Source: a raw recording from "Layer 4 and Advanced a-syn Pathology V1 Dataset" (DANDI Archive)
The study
Alpha-synuclein preformed fibrils, which seed Lewy-like aggregates, were injected into mouse primary visual cortex (V1). Neuronal calcium was then imaged in vivo, in layer 4 (Scnn1a-Cre:GCaMP8s mice, 3-6 months after injection) and at advanced pathology (Thy1-jRGECO1a mice, 11-13 months).

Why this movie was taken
It is one of many runs, spontaneous or with visual stimulation, collected to follow V1 activity; it was not picked for what it shows. Live Scnn1a-Cre:GCaMP8s mouse 1461, 4 months after injection; the file does not say whether it got fibrils or was a control. The run is labelled DG, read as drifting gratings; stimulus times are not stored. Two-photon GCaMP8s, mainly in layer 4 excitatory neurons, brightens when they fire and does not label aggregates. Left: fluorescence. Right: same field, dF/F above each pixel's 30th percentile, black 0% to white +80%; fine speckle is noise, embossed edges are tissue motion. Imaged at 10 Hz, 4 raw frames averaged (0.4 s per movie frame), 150 frames, 0-59.6 s, an excerpt (raw frames 124-723 of 1500). Rigidly aligned and smoothed; bleaching not corrected. Spatial scale not recorded; the picture may be rotated or mirrored.

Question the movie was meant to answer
Which cells, if any, change in calcium signal during the run, when, where, and are any changes shared between cells?

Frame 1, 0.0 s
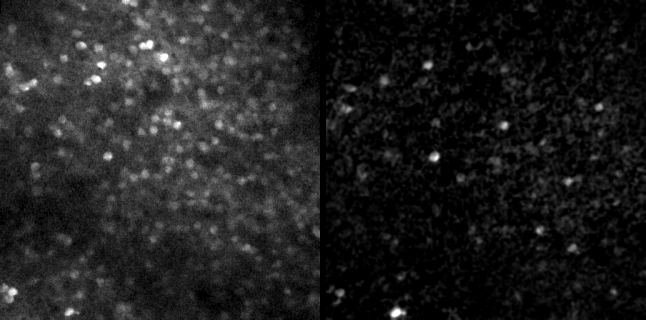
Layer 4 excitatory neurons of the mouse's visual cortex are sparsely active as this excerpt opens. About a dozen scattered cell bodies stand clearly above their own baselines in the dF/F view, the strongest near the lower edge and another left of centre, while most labelled neurons stay near baseline. Resting brightness is a poor guide to firing: several of the brightest somata in the fluorescence view barely register in dF/F, so their brightness probably reflects indicator level or steadily raised calcium.

These cells are known to receive visual input from the thalamus, excite one another locally and pass signals to other layers, with inhibition restraining them. Spikes open voltage-gated calcium channels; calcium binds GCaMP8s, which brightens quickly and fades over a few hundred milliseconds or longer as calcium is cleared. Each 0.4 s frame therefore blends closely spaced spikes.

If gratings are being shown, differently tuned cells should respond at different times, whereas arousal or spontaneous network events could recruit many together. Seeded alpha-synuclein might disturb this balance, but this animal's treatment is unknown and aggregates are unlabelled. The active cells are intermixed with quiet neighbours, with no obvious field-wide event. One frame cannot show whether their signals are rising or decaying, or what drives them.

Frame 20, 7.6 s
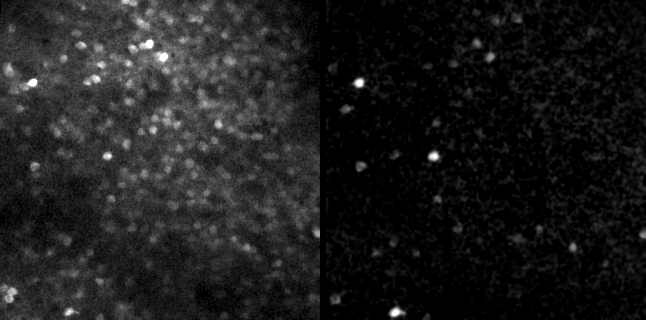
Layer 4 neurons are now firing in turn: the set of active cells changes within seconds while one cell stays on. The neuron left of centre remains high throughout, which implies repeated spiking, since a single GCaMP8s transient would have faded. A cell in the left part of the field is strongest at 2.0-2.8 s, has mostly decayed by 4.0 s, and flares again more weakly near 5.6 s. A small group toward the lower right gathers from about 2 s, with one member joining only at 4.0 s, and fades after 5.2 s; a neighbouring pair near the top peaks around 4.8-5.2 s. An upper-left neuron climbs from about 4 s and is still strong now. The lower-edge cell weakens, then recovers.

A weak, field-wide rise comes twice, at 2.0-2.8 s and again at 4.0-6.0 s, with a dip between them, and is gone by 6.4 s. It could be shared neuropil activity driven by a grating or arousal, but edge artefacts near the top at 2.4-4.0 s mean tissue movement may contribute. Staggered peaks fit differently tuned cells, though without stimulus times spontaneous firing fits too.

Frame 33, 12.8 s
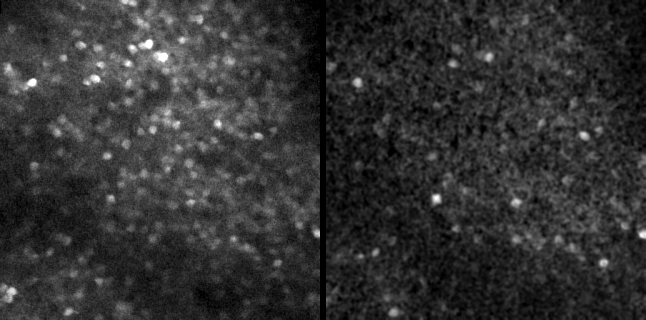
Layer 4 activity is passing from one set of neurons to another. The long-active cell left of centre stays high until about 9.6 s, then declines to near baseline by 12.8 s. That is slow for GCaMP8s clearance alone, so its firing probably tapered off rather than stopped abruptly. The upper-left and lower-edge neurons weaken over the same seconds, possibly because they are losing a common drive.

Other cells take over at different times. The neuron just below the left-of-centre cell rises by 8.4 s and remains active. The left-field cell that fired near 2.4 s comes back: it is clear by 9.2 s, peaks near 10.0 s and is gone by 12.0 s, so the same neuron is recruited repeatedly. Later, a cell on the right becomes clear by 11.2 s, a lower-right cell follows by 11.6 s, and a right-edge cell that had been active earlier strengthens again around 12.8 s.

This turnover fits a change in visual drive across differently tuned cells, but spontaneous firing could produce it too. The background rises at 8.4 s, dips at 12.0 s and rises again at 12.8 s; because fading cells keep fading, it does not reflect uniform recruitment, and neuropil activity or slight focus shifts could explain it.

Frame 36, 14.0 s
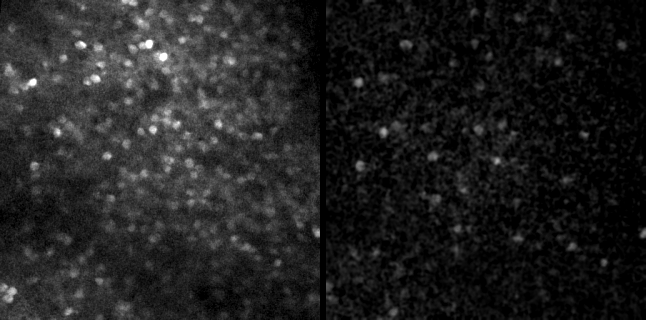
Layer 4 activity falls across much of the field while a mostly left-sided set of neurons switches on again. The cell below the earlier long-active one loses much of its signal between 12.8 and 13.2 s and is weak by 14.0 s, as expected if its sustained firing stopped and calcium was being cleared. The right, lower-right and right-edge cells also fade by 14.0 s. Another right-side neuron peaks around 13.2 s and is nearly gone by 14.0 s, more like a brief burst than sustained firing.

Against this decline, two neurons in the left part of the field become clear at 13.6 s and persist. They are not newcomers: both also fired together near 2.8 s and near 10 s, so they probably share an input that recurs. A central cell and an upper-left cell are stronger by 14.0 s. Their opposite direction argues against a uniform brightness change as their cause. The background drop could reflect less shared neuropil input, perhaps after a grating ended or changed, but a slight focus shift could exaggerate the fading.

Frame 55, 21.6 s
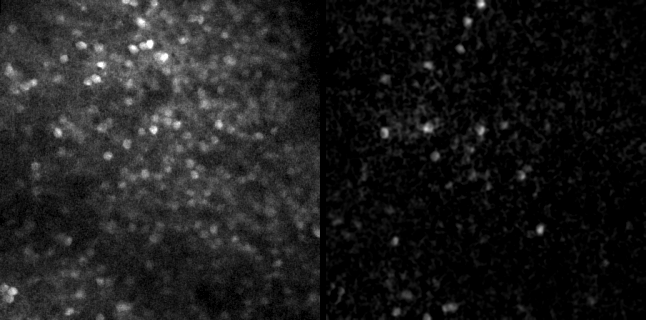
Layer 4 activity turns over again, moving rightward and then to other cells. The left-sided neurons active at 14.0 s are quiet by 15.2 s, as a right-side cell and a lower-right cluster come on. The right-side cell stays strong through 16.8 s and then fades. A lower-left neuron is strongest at 16.4-17.6 s and remains detectable to 21.6 s, which suggests repeated spiking.

One of the earlier left neurons returns at 17.6 s beside an active neighbour, and is rising again at 21.6 s. Its main bouts, near 10.0, 14.0, 17.6 and now 21.6 s, come about 4 s apart. Such even spacing favours a repeating stimulus, such as a grating cycle, over irregular spontaneous bursts, though one cell cannot settle it. By 21.6 s a lower-right neuron, bright since about 20 s, is joined by cells near the top and centre.

The background is high at 15.2 s, near zero at 19.2 s, up at 20.4 s and low again at 21.6 s. Shared neuropil activity could swing this way, but so could focus shifts. A left cell that jumps up at 18.8 s and is still bright at 19.2 s, against that drop, is firing on its own schedule.

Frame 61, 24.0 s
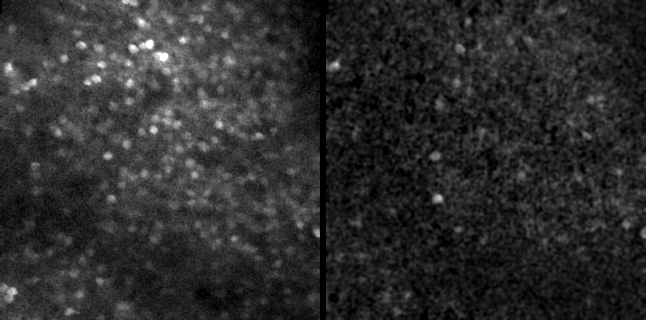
Layer 4 neurons hand over activity once more, and this time the somatic responses thin out as a diffuse signal builds. The left neuron peaks at 22.0 s and is nearly gone by 22.8 s, with its left-of-centre companion, a steep fall consistent with spiking stopping and calcium being cleared. The lower-right cell has faded by 22.4 s. Right of centre, two adjacent neurons overlap but stagger: one is strongest at 22.0-22.4 s, its neighbour near 22.8 s, and both dim over the next second. Neighbours may share input yet fire separately.

A left-edge neuron climbs to a peak near 23.6 s, and a cell below and left of centre goes from faint to the strongest in the field by 24.0 s, also emerging in raw fluorescence, so its spiking has just begun.

The background rises from 22.8 s, first clearly at upper right, then widely by 24.0 s. Neuropil input is possible, but dark patches over some bright left somata suggest a focus shift contributes.

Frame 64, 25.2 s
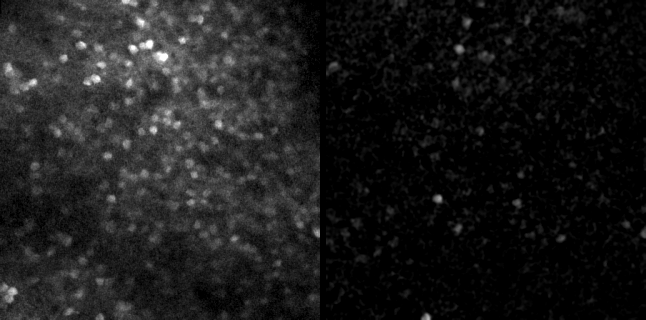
Layer 4's diffuse signal collapses while a few neurons keep firing or begin to fire, so the somatic and background signals separate. An upper neuron left of centre jumps from faint at 24.0 s to the strongest in the field at 24.4 s, then dims through 25.2 s. This fast rise and slower decay fit a short burst followed by calcium clearance. Its soma is already among the brightest in raw fluorescence, so high resting brightness does not mean a cell is unresponsive. A thin extension beside it at 24.4 s may be a dendrite sharing the calcium rise, but it lasts one frame and could be motion.

The cell below and left of centre stays bright throughout, suggesting continued spiking. A neuron to its right and another farther right peak at 24.8 s and fade, while a lower-edge cell appears at 25.2 s. The left-edge cell has dimmed.

The background eases from 24.0 s, then drops sharply by 25.2 s. Falling neuropil input or a focus shift could explain this, and the shift could also exaggerate the weaker cells' fading.

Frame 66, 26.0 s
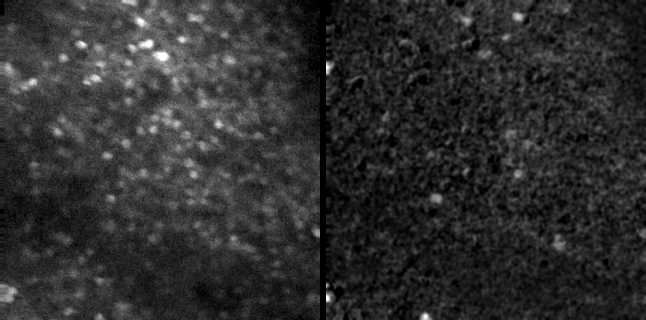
Layer 4 activity passes to another small set of neurons as the diffuse signal returns and the tissue moves. The upper neuron left of centre that burst at 24.4 s is indistinguishable from background by 25.6 s, so its calcium has largely cleared. The cell below and left of centre holds nearly steady above its surroundings from 25.2 to 26.0 s, consistent with continued spiking at a lower level than at 24.8 s. The lower-edge cell, just appearing at 25.2 s, is much stronger at 25.6 s and still high at 26.0 s. A neuron near the top, right of centre, switches on at 25.6 s and stays on, while a lower-right cell brightens and one right of centre becomes distinct by 26.0 s.

The background rises at 25.6 s, before embossing becomes obvious at 26.0 s, so neuropil activity may contribute, perhaps with arousal as the mouse moves. Focus change could also produce it. Bright patches at the left edge at 26.0 s sit where the image is jaggedly displaced and should not be counted as firing.

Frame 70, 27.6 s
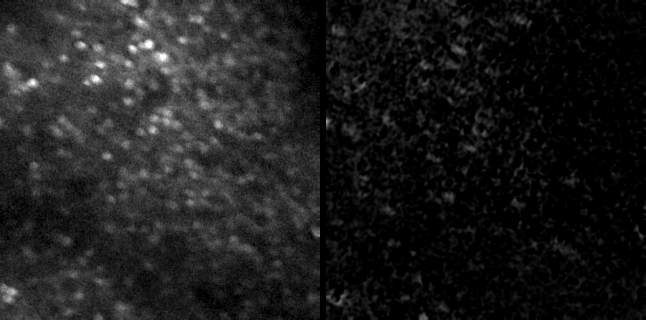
Layer 4's active cells largely drop out over this interval, but tissue movement makes it unclear how much of that is firing ending. At 26.4 s the top cell right of centre, the lower-edge cell and the cell below and left of centre are still above baseline, so their calcium had not cleared when the diffuse signal first eased. By 26.8-27.2 s all three are weak or smeared.

One exception is the upper neuron left of centre that burst at 24.4 s and was quiet by 25.6 s: it brightens again at 26.8 s, stays high at 27.2 s and fades in dF/F by 27.6 s. It also brightens in raw fluorescence, consistent with a second short burst, but a very bright soma sits next to it and shifting tissue may contribute.

The background then sinks far below its 26.0 s level, most deeply on the right, as raw fluorescence darkens there and embossing spreads. This lopsided loss fits a tilt or focus shift, probably from the mouse moving, better than silenced neurons, though reduced neuropil input could add to it.

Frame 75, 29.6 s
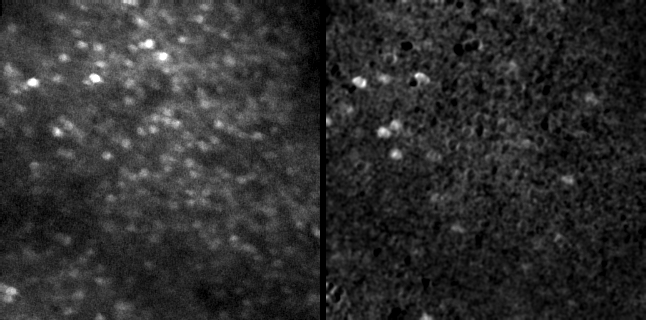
Layer 4 firing re-emerges in a left-sided group that joins in one cell at a time. A left neuron switches on first, jumping from near baseline at 27.6 s to the strongest in the field at 28.0 s. It stays high through 29.2 s, also standing out in raw fluorescence, so repeated spiking is likely. A second left neuron below it, the one that had returned repeatedly up to 22 s, is strong at 28.8 s, and two close neighbours follow at about 29.2 s, with all three still active at 29.6 s. These steps of 0.4-0.8 s could reflect shared visual drive or local excitation, but stimulus times are missing.

Elsewhere, two adjacent neurons below and left of centre are up together at 28.4-28.8 s. One fades by 29.2 s and the other, which had also been active at 24-26 s, by 29.6 s, more like brief bursts.

The background recovers, including on the right, which fits tissue returning toward focus, although neuropil input may add to it. By 29.6 s, paired dark and bright edges at bright upper-left somata indicate renewed movement, so the apparent rise there is uncertain.

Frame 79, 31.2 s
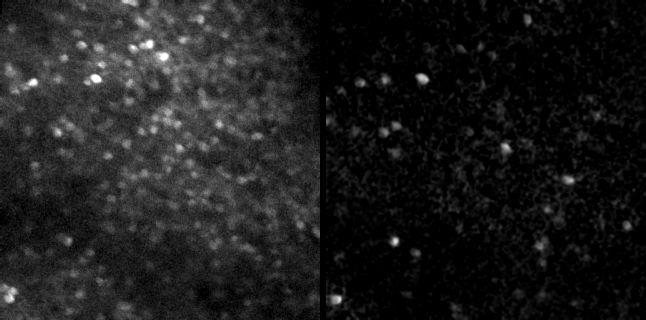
Layer 4 activity passes from the left-sided group to a scattered set of neurons, while one upper-left cell shows a sustained response. That cell's uncertain rise at 29.6 s now looks genuine: it is the strongest in the field at 30.0 s, after the paired edges largely clear, and stays high through 30.8 s before easing at 31.2 s, which suggests repeated spiking.

The left pair and the cell below them stay bright to 30.4 s, then dim together, the lower one almost to background by 31.2 s. Similar offsets suggest a shared input waning. A cell left of centre is brief, clear at 30.0 s and gone by 30.8 s. In the lower left, one neuron peaks around 30.0-30.4 s and fades as its neighbour strengthens by 31.2 s, so adjacent cells again fire in turn. A central neuron switches on at 30.8 s, and right-edge and lower-right cells are clearer by 31.2 s.

The background falls steadily, from less neuropil input or a focus shift, but these late onsets run against it.

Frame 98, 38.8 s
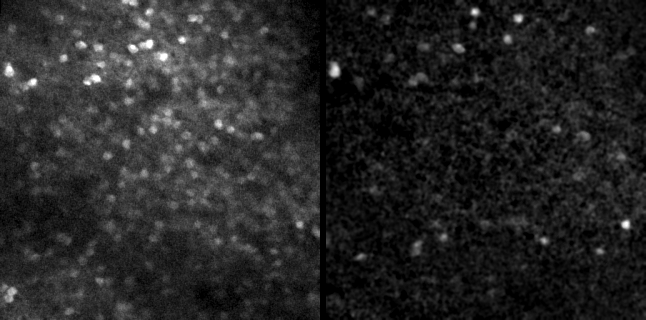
Layer 4 activity surges, nearly falls silent at 34.8 s, then resumes in largely different neurons. The upper-left cell that was easing at 31.2 s strengthens again by 32.4 s, alongside two upper neurons, so its firing had renewed rather than ended. By 33.6 s these three are fading and the left pair is bright again, as recruitment reaches its broadest so far, about a fifth of the cells that respond in this field, at 33.2-34.0 s. The pair's repeated joint recruitment strengthens the case for shared input or mutual excitation, though a stimulus cannot be assigned.

Within 0.8 s, by 34.8 s, somata and background are both low; a common loss of drive or a focus shift could explain this. A top neuron right of centre then switches on at about 36 s, is strongest near 37.2 s and is easing at 38.8 s. The right-edge cell, active to 33.6 s and dim at 34.8 s, rises again near 36.4 s, dips at 38.0 s and is bright at 38.8 s, so it probably fires in separate bouts.

By 38.8 s two more top cells and a left-edge neuron are up. The left-edge cell also brightens in raw fluorescence, but dark borders nearby mean movement may inflate its rise.

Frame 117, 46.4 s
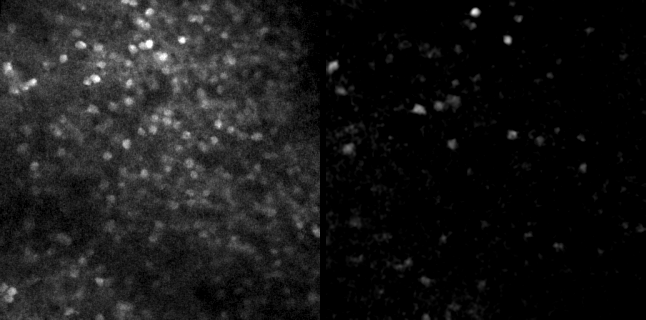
Layer 4 activity splits into separate bouts and one long response, before most signals drop at 46.4 s. The top neuron right of centre that was easing at 38.8 s recovers and stays well above baseline to 46.4 s, outlasting a single GCaMP8s transient and so implying repeated spiking. By contrast, a right-side cell jumps from faint at 38.8 s to among the strongest in the field at 40.0 s, visible in raw fluorescence too, dims at 42.0-42.4 s, fires again near 43.2 s and then declines. Close neighbours below it light up by 44.0 s, while it is only moderately active.

Left of centre, a neuron comes on near 39.6 s, dips at 42.4 s, peaks at 43.2-44.0 s and is fading by 46.4 s, when a cell beside it appears. The right-edge cell is also low at 42.0-42.4 s and returns with a neighbour by 44.0 s. Some movement accompanies this shared dip, but it cannot be the whole cause: the long-active cell holds steady and another top cell peaks at 42.0-42.4 s. That top cell is strong at 38.8, 42.0 and 46.4 s, roughly every 4 s, in alternation with the others, as expected if a repeating stimulus engages differently tuned cells in turn.

The 46.4 s collapse is deepest on the right, where raw fluorescence also darkens, so a tilt or focus shift probably adds to any loss of neuropil input.

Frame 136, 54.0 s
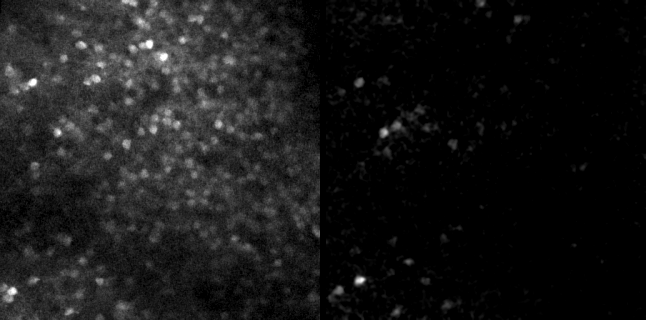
Layer 4 activity lets go of its earlier set, then rebuilds in a top cell and mainly left-sided neurons. The long-active upper neuron right of centre is weaker at 47.6 s, faint at 48.8 s and lost by 50.4 s, consistent with its sustained firing ending and calcium being cleared. Most other cells active at 46.4 s fade over the same seconds.

A different top neuron right of centre then switches on at 50.0 s, is the strongest in the field at 50.8 s and has faded by 52.8 s. A left neuron builds from about 49 s, is strongest at 52.0-52.8 s and is easing at 54.0 s, implying repeated spiking. Below it, another cell is active at 49.6-50.4 s, quiet at 51.6 s and bright again at 54.0 s, now with a neighbour that emerged by 52.8 s. A lower-left corner cell also fires twice, near 48.8 and 53.2 s, dimming as a nearby cell becomes the strongest in the field. In both cells the bouts are about 4 s apart, which fits recruitment by a repeating stimulus.

The background rises broadly at 48.8 s without matching somatic recruitment, and again at 52.0-53.2 s, then falls by 54.0 s, mostly on the right. Neuropil input or focus shifts could explain it, but the late left-sided rises run against the fall.

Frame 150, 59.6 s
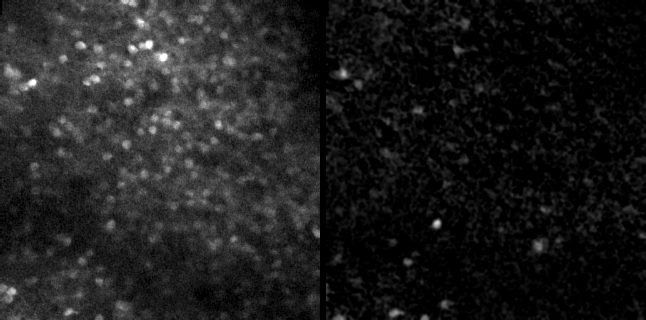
Layer 4 activity passes from the left pair to a lower-left group, then to scattered cells as the excerpt ends. The left neurons bright at 54.0 s have fallen close to baseline by 54.8 s, also dimming in raw fluorescence, so their spiking probably stopped together; both make a weaker, brief return at 58.0 s, again about 4 s later. The strong lower-left cell keeps firing to 56.8 s; its corner neighbour and a lower-edge cell strengthen by 56.0 s, and all three weaken by 58.0 s. Shared drive could explain this, though the background drops too.

The cell below and left of centre is active at 56.0 s, lost at 57.6 s, faint at 58.8 s and the strongest in the field at 59.6 s, implying separate bouts. A lower-edge neighbour is briefly among the strongest at 58.0-58.8 s. An upper-left neuron stays active through most of the interval, peaking at 58.8 s; its neighbour's rise at 59.6 s is smeared, so movement may contribute.

Across the excerpt, small groups share timing, but somatic firing never becomes field-wide. The recurrence of bouts at about 4 s makes a repeating stimulus the likelier pacemaker, though its times are not stored and whether pathology matters remains unresolved.

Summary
Layer 4 excitatory neurons combine thalamic input with local excitation and inhibition; in mouse V1 the thalamic and cortical inputs to a layer 4 cell are similarly tuned [PMC5199194]. Their spikes admit calcium, which GCaMP8s reports. Here they fire sparsely, and small active groups replace one another within seconds. At 0.0 s about a dozen scattered somata are active, and one left of centre stays high until about 9.6 s, implying repeated spiking. Different sets follow at 12-14 s and 15-22 s. An upper neuron bursts at 24.4 s and probably again at 26.8 s. Movement obscures activity around 26-27.6 s, then left-sided neurons join one by one from 28.0 s. Recruitment is broadest at 33.2-34.0 s, about a fifth of responding cells, collapses by 34.8 s and returns by 38.8 s in largely different cells. An upper neuron stays active from about 36 to 48 s, a left-sided group rebuilds by 54.0 s, and lower-left cells follow at about 56 s. A diffuse signal rises and falls, sometimes against the somata; neuropil input and focus shifts probably both contribute. From 46.4 s the whole field averages about 9% dimmer, so late dF/F reads low.

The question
The movie answers most of this. Many scattered neurons clearly change: compare 0.0, 21.6, 38.8 and 59.6 s, when largely different sets are active. Many of these changes share a clock. Bouts tend to start every 4.0 s: one left neuron peaks near 10.0, 14.0, 17.6 and 22.0 s and again near 50.0, 54.0 and 58.0 s. About 45% of the responding cells show this period, as do 26-37% in three other mice's grating runs, but only 5-8% in two spontaneous runs, one from this mouse. The gratings therefore probably pace the firing. Some cells fire together, such as the left neurons at 29.6 s and again at 54.0 s, but co-active cells are spread across the field and close neighbours are no more alike than distant ones. No field-wide somatic event appears. Around 26.0-27.6 s and at 46.4 s, movement or focus change makes rises and losses unreliable. Without stimulus records or a known treatment, the movie cannot show which grating drives which cell or whether pathology matters.

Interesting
1. Neurons return on a 4 s beat, but not on every beat. A cell tuned to a few directions would skip the others; a top cell is strong at 38.8, 42.0 and 46.4 s while others dip. The beat is well supported, its link to tuning is a guess. Test by aligning all 1500 frames to the stimulus log, if it exists. (The cell brightest at 59.6 s lies lower than the one active at 24-26 s, so it is probably a different neuron.)

2. Adjacent neurons often overlap but stagger, as at 22.0-22.8 s and 30.0-31.2 s. This fits the salt-and-pepper mix of preferences in mouse V1 [PMC3662720]; common drive with local inhibition could also produce it. Confidence is moderate, because somata may contaminate each other. Test with neuropil-corrected, unaveraged traces against distance-matched shuffles.

3. The diffuse signal also carries the 4 s beat, yet can separate from somatic firing, rising at 48.8 s without matching recruitment. The beat suggests visually driven neuropil input, with arousal or focus shifts adding slower swings. Confidence is low for any single rise. Test with a calcium-insensitive reference fluorophore, plus pupil and running records.

